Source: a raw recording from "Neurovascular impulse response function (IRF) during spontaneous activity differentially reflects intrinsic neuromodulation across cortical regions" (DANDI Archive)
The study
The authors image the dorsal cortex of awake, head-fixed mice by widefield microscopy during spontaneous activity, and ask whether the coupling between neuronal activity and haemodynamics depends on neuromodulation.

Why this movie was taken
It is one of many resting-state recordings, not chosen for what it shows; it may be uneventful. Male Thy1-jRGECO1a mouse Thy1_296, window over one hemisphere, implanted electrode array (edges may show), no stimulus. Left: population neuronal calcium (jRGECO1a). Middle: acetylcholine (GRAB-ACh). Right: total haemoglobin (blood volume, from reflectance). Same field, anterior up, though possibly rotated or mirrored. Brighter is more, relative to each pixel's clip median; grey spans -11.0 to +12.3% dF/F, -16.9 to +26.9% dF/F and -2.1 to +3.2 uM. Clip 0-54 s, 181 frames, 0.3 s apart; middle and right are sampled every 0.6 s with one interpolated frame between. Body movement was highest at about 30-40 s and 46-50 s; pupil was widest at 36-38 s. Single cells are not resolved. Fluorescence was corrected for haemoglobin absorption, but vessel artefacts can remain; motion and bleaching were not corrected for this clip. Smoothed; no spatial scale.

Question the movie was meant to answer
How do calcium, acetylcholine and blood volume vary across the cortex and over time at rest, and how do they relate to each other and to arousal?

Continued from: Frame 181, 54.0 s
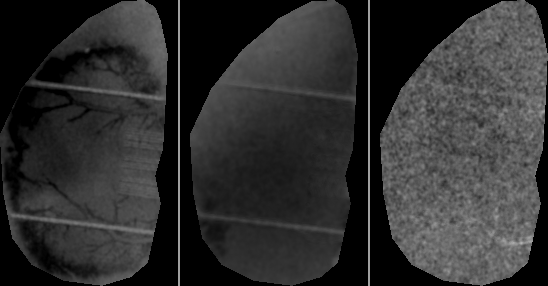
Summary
In this cortex, excitatory networks, basal forebrain cholinergic input and arterioles form coupled but separable systems. From 0 to about 30 s they cycle roughly every six seconds. Medial and posterolateral calcium surges (3.9, 9.3, 15.9, 22.5, 26.4 s) accompany rising acetylcholine, and lateral bursts tend to come as it falls or is low (12.0, 18.0, 24.9 s). Acetylcholine rises and falls almost globally, with troughs at 8.4, 13.8, 19.8 and 25.2 s and a shallow one near 29 s. Most rises coincide with small increases in movement and whisking (8-10, 14-18, 22-24, 26-28 s), so the cycle is probably a series of small arousals. Blood volume swings with it.

Stronger movement replaced this cycle with a sustained state. Calcium erupted at 32.4-32.7 s, medial calcium stayed high to 38.1 s with lateral calcium near its median, acetylcholine peaked near 36.6 s, and medial arterial branches filled. Calcium collapsed by 38.4 s, the arterial branches drained from 39.0 s, and acetylcholine fell steadily from 38.4 to 43.8 s. A second bout repeated this order: calcium surged at 47.1 s and was gone by 49.8 s, then acetylcholine fell through 54.0 s.

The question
The movie answers this partly. Calcium varies most by region and fastest (16.2, 26.4 s). Acetylcholine is more global and slower: overall it follows calcium by about 0.3 s before 30 s (r about 0.8) and 0.6 s afterwards (r about 0.9), in line with the covariance reported with these two sensors (PMC11177117). Medial calcium and acetylcholine both track body movement across the clip (r about 0.9 and 0.8, 27 two-second bins), and acetylcholine lows come when the animal is still (6-8, 12-14, 42-44, 52-54 s). Arterial filling follows medial calcium by about 0.6 s before 30 s (r about 0.75) and 0.9 s during the bouts (r about 0.9), which fits arteriolar dilation. Total blood volume is more mixed: it dips briefly during bouts (33.0, 36.6, 47.4 s), sometimes rises before local activity (13.2 s), and does not drain with low acetylcholine at 43.8 s. The implant strips scarcely share these swings, so they are not simply displacement. Whether acetylcholine changes the coupling is unresolved: there are only two strong bouts, movement drives all three signals, and vessel residue contaminates calcium (7.8, 54.0 s).

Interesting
1. Medial calcium collapses while acetylcholine is still high (38.4, 49.5 s). Cholinergic tone may permit the active state without sustaining it, but acetylcholine starts down within about half a second to a second, so slow clearance or sensor unbinding could imitate this. Low to moderate confidence; image cholinergic axon calcium and noradrenaline together, and silence basal forebrain mid-bout.

2. The clip's rest is not one state. Small movements bring miniature versions of the large bouts, including arterial filling at 16.8-17.4 s almost as strong as at 34-36 s. Resting coupling may therefore be largely small-arousal coupling. Moderately sure, as movement is known only in two-second means; align many twitches at full rate, and compare with strictly still periods.

3. The anteromedial acetylcholine focus swings about 1.4 times as much as the cortex and the posterolateral one about 1.2 times. Both brighten at peaks (36.6 s); the anteromedial focus is also among the lowest areas at early troughs (8.4, 13.8 s) and the posterolateral one is slightly darker than its surroundings later (43.8, 54.0 s). The map of swing size is nearly the same before and after 30 s, so fixed sites of dense innervation or sensor expression are likelier than independent release. Moderately sure; map axons and sensor histologically, and calibrate with applied acetylcholine.

